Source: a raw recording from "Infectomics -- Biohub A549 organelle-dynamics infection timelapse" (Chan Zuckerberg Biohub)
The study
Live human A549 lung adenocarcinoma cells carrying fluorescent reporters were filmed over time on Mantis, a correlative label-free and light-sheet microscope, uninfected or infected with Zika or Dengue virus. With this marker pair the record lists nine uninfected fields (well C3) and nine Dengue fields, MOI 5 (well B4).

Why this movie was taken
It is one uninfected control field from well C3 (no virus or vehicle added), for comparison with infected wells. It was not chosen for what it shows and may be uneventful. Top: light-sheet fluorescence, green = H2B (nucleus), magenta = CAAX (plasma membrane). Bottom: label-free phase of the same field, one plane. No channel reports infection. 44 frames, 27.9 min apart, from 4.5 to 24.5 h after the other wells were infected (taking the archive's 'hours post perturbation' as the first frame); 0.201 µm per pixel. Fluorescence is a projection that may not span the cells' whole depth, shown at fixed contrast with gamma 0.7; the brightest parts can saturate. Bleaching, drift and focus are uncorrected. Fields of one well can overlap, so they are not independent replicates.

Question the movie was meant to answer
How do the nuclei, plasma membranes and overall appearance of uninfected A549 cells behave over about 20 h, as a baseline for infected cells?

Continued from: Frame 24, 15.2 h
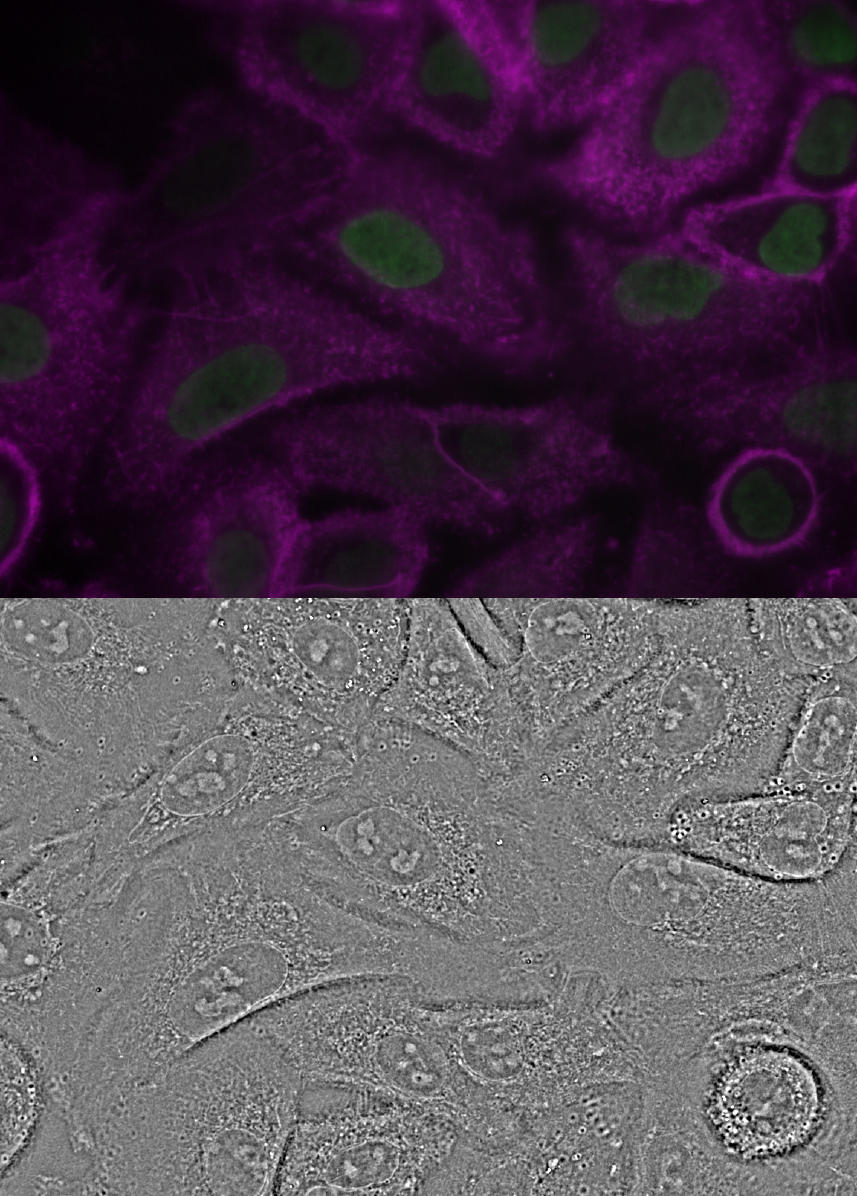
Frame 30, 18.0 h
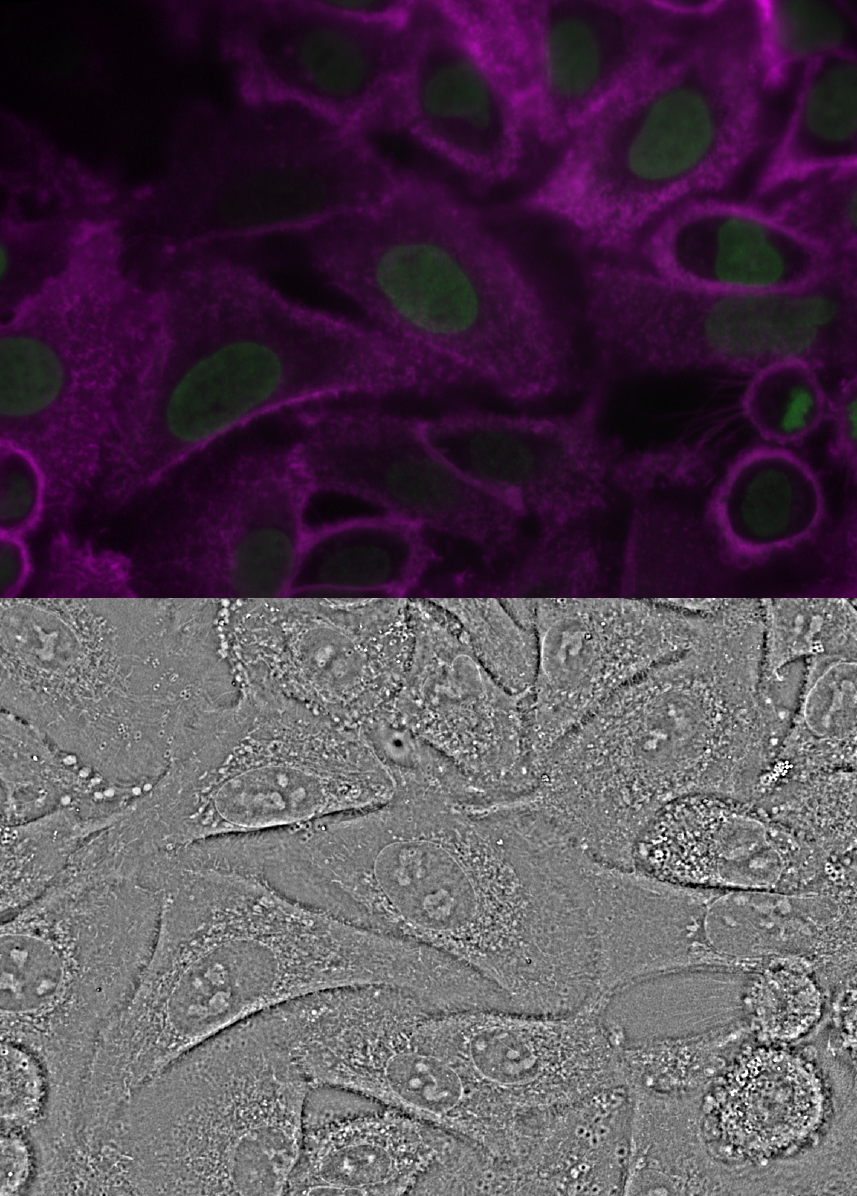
Mitosis appears for the first time since the movie began, in two cells at opposite edges. At the lower left edge, a rounded cell with a smooth nucleus at 16.6 h holds a condensed H2B clump at 17.1 h. By 17.5 h it has become two rounded profiles, each with its own compact H2B mass, and by 18.0 h both nuclei are larger, so it has divided.

A flat cell at the right edge follows. At 17.1 h it is still spread, with a smooth nucleus. By 17.5 h it has rounded within a CAAX-bright cortex, and its H2B is condensed into an irregular chromosome mass, consistent with prometaphase or metaphase. Cortical actomyosin and osmotic swelling probably drive the rounding, while CAAX-labelled retraction fibres stay anchored across the bared substrate and may guide respreading. By 18.0 h a smaller rounded cell holds a compact chromatin bar, with a second dense H2B mass and rounded body at the frame edge. This fits late anaphase or telophase with cytokinesis under way.

The rounded cell below it keeps smooth, uncondensed H2B for hours, and CAAX-rimmed blebs line its margin by 17.1 h. Mitosis is not shown there. In HeLa cells, partial loss of adhesion can round an interphase cell through actomyosin remodelling (PMC10165398), so weak adhesion could explain it. The upper oval-nucleus cell keeps moving rightward, and a gap opens behind it.

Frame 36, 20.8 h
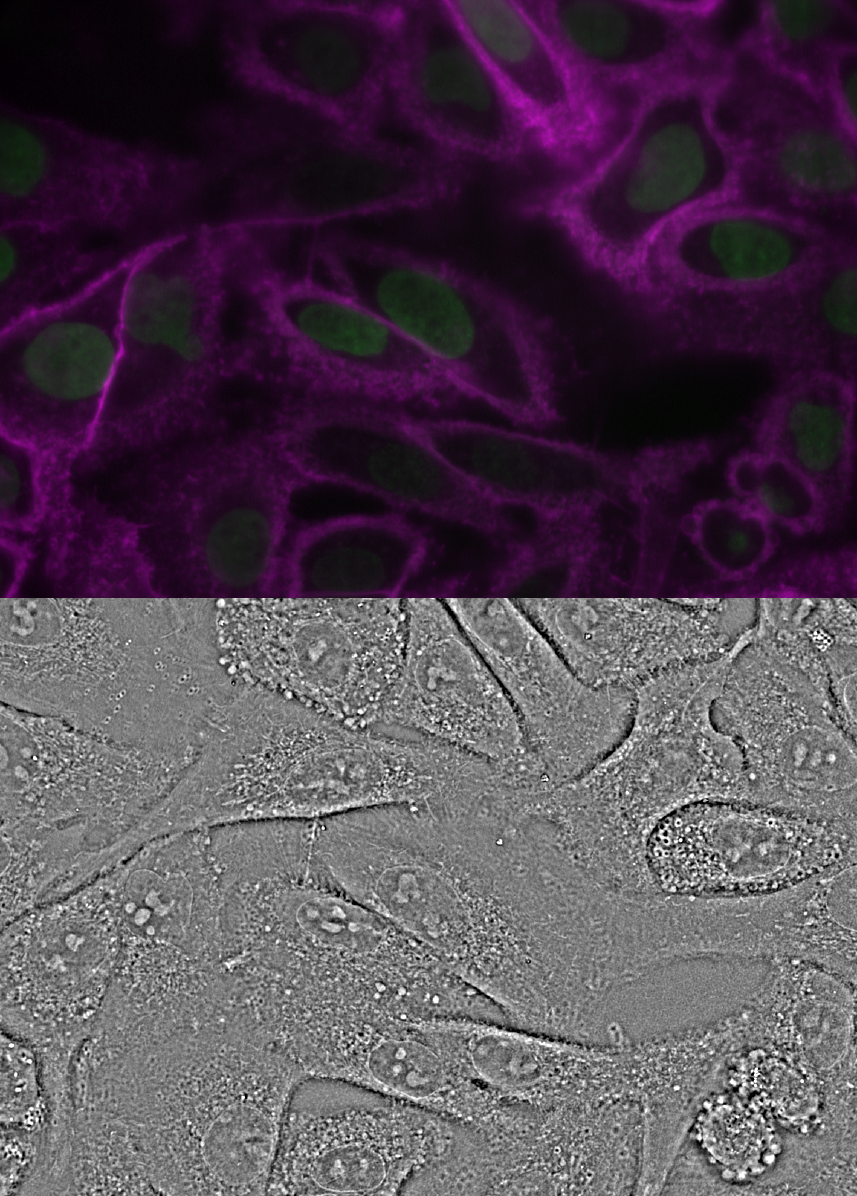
The central oval-nucleus cell divides, going from a smooth interphase nucleus to cleavage in under an hour. At 18.5 h its H2B has condensed into irregular clumps, consistent with prometaphase, while the body retracts onto CAAX-labelled fibres. By 18.9 h two blebbing daughters are joined at a narrow waist, probably as an actomyosin ring constricts. By 19.4 h both are respreading with small, lobed nuclei, which then enlarge as chromatin decondenses. The right daughter's nucleus becomes a smooth oval as it slides against the upper oval-nucleus cell; its sister's stays irregular. CAAX weakens between them, though thin lamella may remain.

The lower-right cell enters mitosis after hours of rounding. Its H2B turns mottled at 19.4 h and has condensed by 19.8 h, and two rounded bodies with H2B appear by 20.8 h, most simply division. Blebbing leaves apoptotic fragmentation possible. Above it, the earlier daughter has flattened, with a decondensed, lobed nucleus.

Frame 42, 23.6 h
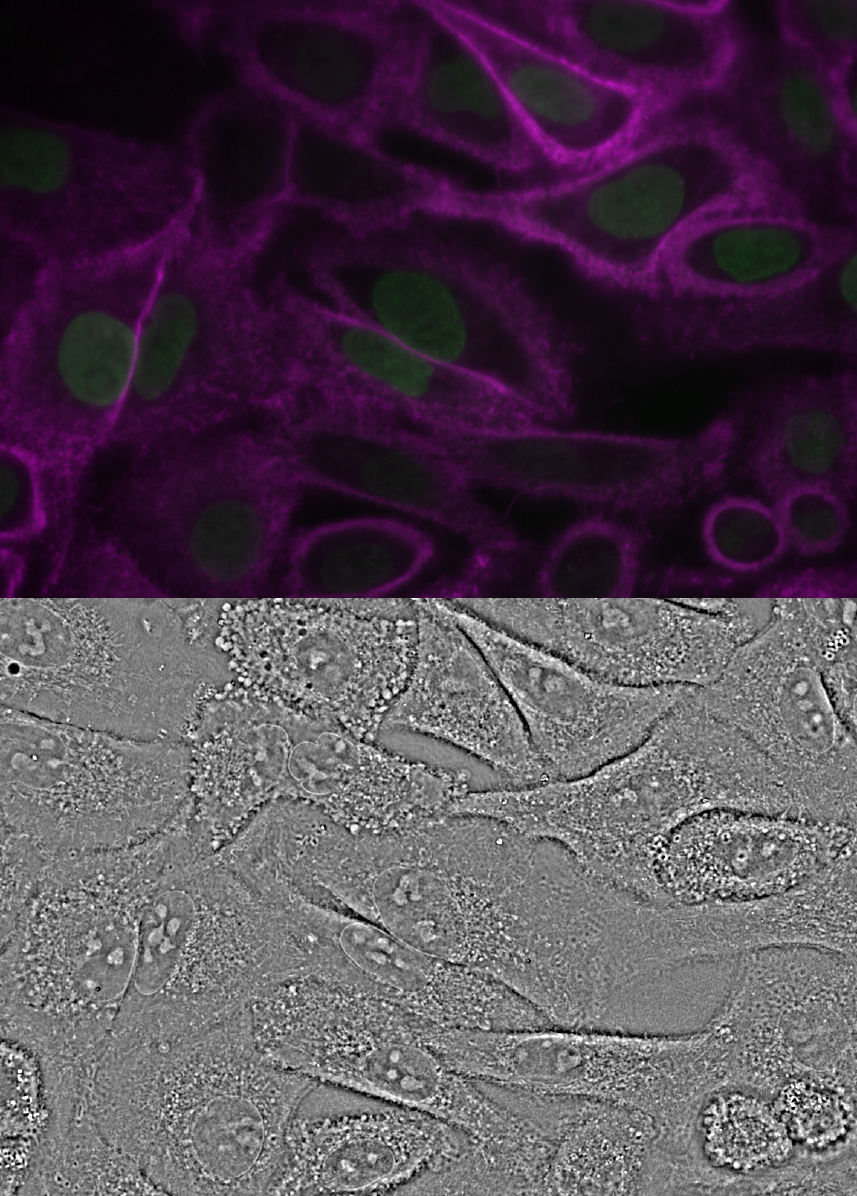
The faint-H2B cell above the central cells divides, passing from flat to two daughters in about an hour. By 21.2 h it has rounded into a smooth sphere, probably through cortical tension and swelling, and its faint H2B has gathered into a narrow plate, consistent with metaphase. By 21.7 h two rounded cells touch, each holding its own H2B mass, so the chromosomes have separated. From 22.2 h the cells flatten, with a thin CAAX border between them, as H2B spreads and dims; two re-formed nuclei are visible in phase by 23.6 h. The rounding leaves bare substrate, and the neighbour to the right extends an arm that meets the right daughter.

The lower-right pair loses its blebs by 21.2 h and keeps two intact CAAX rings around diffuse H2B, favouring division over apoptotic fragmentation. Both stay rounded almost three hours, far longer than the new daughters, probably because adhesion is poor.

The earlier daughter's irregular nucleus smooths into an oval, so that irregularity was temporary. At the lower edge, another cell rounds by 23.1 h, leaving fibres; a flatter profile follows, but division is not shown.

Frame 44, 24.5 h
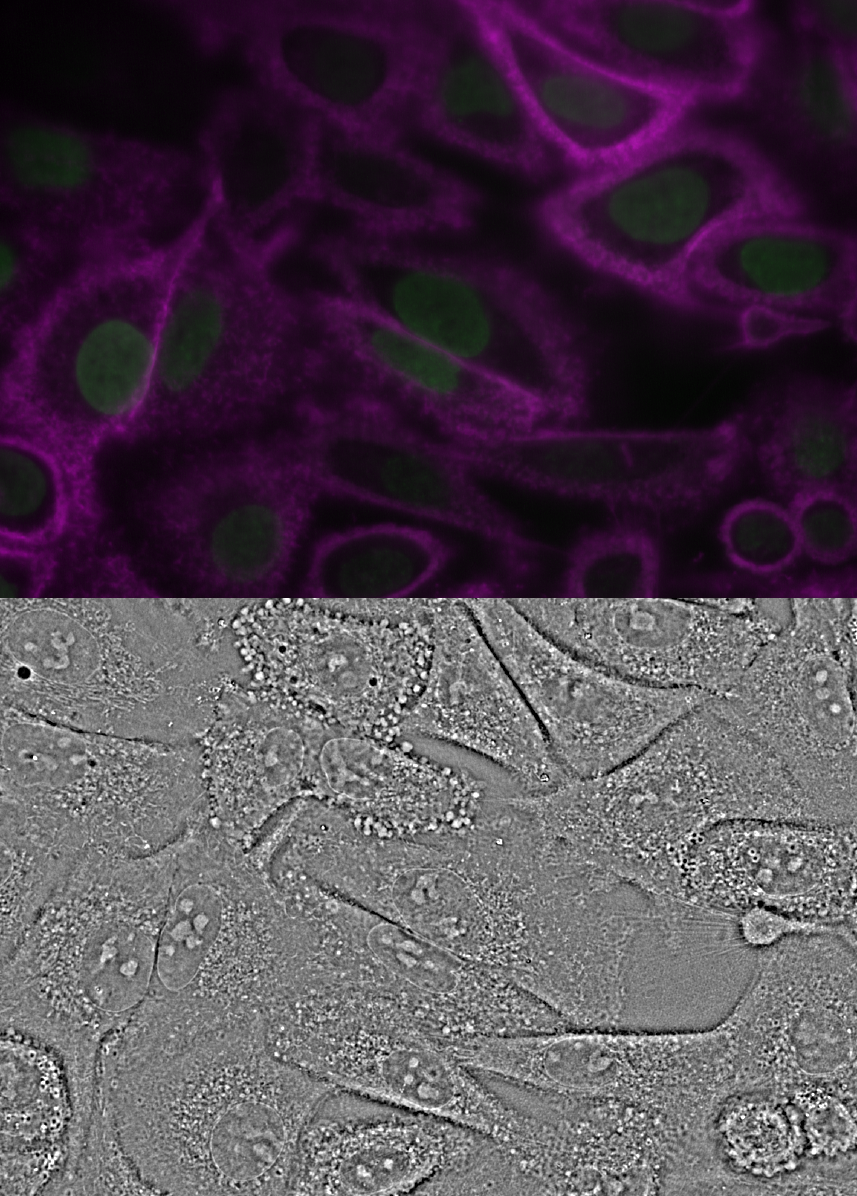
Cells at the right are pulling back protrusions, reopening substrate just as the movie ends. Beneath the compact oval cell, a broad lamella narrows to an arm by 24.0 h, then collapses by 24.5 h into a small CAAX-rimmed knob on a stalk, with fine, probably retraction, fibres fanning across the bared gap. Adhesion release and actomyosin contraction probably drive this. The knob has no visible H2B and lies at the end of a process, so it looks like a retracted tip rather than a separate dying cell.

The neighbour's arm to the faint-H2B right daughter thins to a tether and its CAAX bridge disappears; that daughter now ends in a blunt, granular margin, so their contact was brief. The lower-right pair remains rounded.

All nuclei shift rightward together, most simply drift, and softer focus weakens CAAX. Over 20 h, this uninfected field shows continual motility, reversible gaps and several divisions, with rounding lasting under an hour or many hours.

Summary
These uninfected A549 cells behave as a loose, motile epithelial sheet in which adhesion, cortical tension and the cell cycle continually reshape each cell. The central pair, probably new daughters, decondensed chromatin, enlarged their nuclei by half or more within 28 min and respread by about 6.8 h, sharing a border marked by CAAX. Neighbours closed gaps by spreading and crawling, while retraction opened others; one arm thinned to a tether at 7.3 h and had let go by 7.8 h. From 9.6 to 12.4 h cells slid about 15 µm past one another in opposite directions, so the sheet did not move as one block. Divisions became visible late: at the lower left edge (17.1–17.5 h), at the right edge (17.5–18.0 h), in the central oval-nucleus cell (18.5–18.9 h), in the long-rounded lower-right cell (probably, 19.8–20.8 h) and in the faint-H2B cell (metaphase plate at 21.2 h, two chromatin masses at 21.7 h). Most daughters flattened, but the lower-right pair stayed round to 24.5 h. Retraction was still opening a gap at the end.

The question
The movie answers it partly. In interphase, nuclei stay intact, smooth or lobed, with clear nucleoli; plasma membranes ruffle, spread and retract; and the sheet rearranges without general collapse (6.8, 12.4, 24.5 h). Rounding, blebbing, bare substrate and retraction fibres all occur without virus, so none alone indicates Dengue. Condensed H2B is seen from 17.1 h, and rounded daughters persist at 24.5 h. H2B intensity is a poor baseline because bright signal roughly halves from 5.0 to 6.8 h and keeps falling; other fields of the same experiment, uninfected and Dengue, fall alike, which fits bleaching. CAAX also weakens, and focus softens. One field, with cells crossing its edges, cannot give division or death rates, and it holds no infected cells for comparison.

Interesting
First, the lower-right cell rounded by 14.3 h, hours before its H2B condensed at 19.8 h, and its daughters failed to flatten. Poor adhesion or stress could explain both; in HeLa cells, partial loss of adhesion can round interphase cells (PMC10165398). I am confident of the rounding, less of the cause; adhesion, cell-cycle and death reporters, plus adhesive coatings, would test it.

Second, one lobed nucleus turned through about a right angle between 8.7 and 9.6 h as its cell migrated, carrying its small lobe to the leading side, where it stayed to 12.4 h. I am confident of the rotation, not of what drives it: microtubule motors or actomyosin flow could both do so. Fast three-dimensional imaging with a lamin marker, with and without dynein or myosin inhibition, would separate them.

Third, some cells at 18.0 and especially 24.5 h have beaded margins in phase, rare in this field at 4.5 h. On the rounded lower-right cell, CAAX rims show that some were membrane blebs; on flat cells the beads could be blebs, vesicles or lipid droplets, possibly reflecting light stress or crowding. Another field of this well already had a beaded cell at 4.5 h, so long imaging is not required. I am fairly sure of the change, unsure of its identity on flat cells; lipid and endocytic dyes, and a well imaged only at the end, would test this.

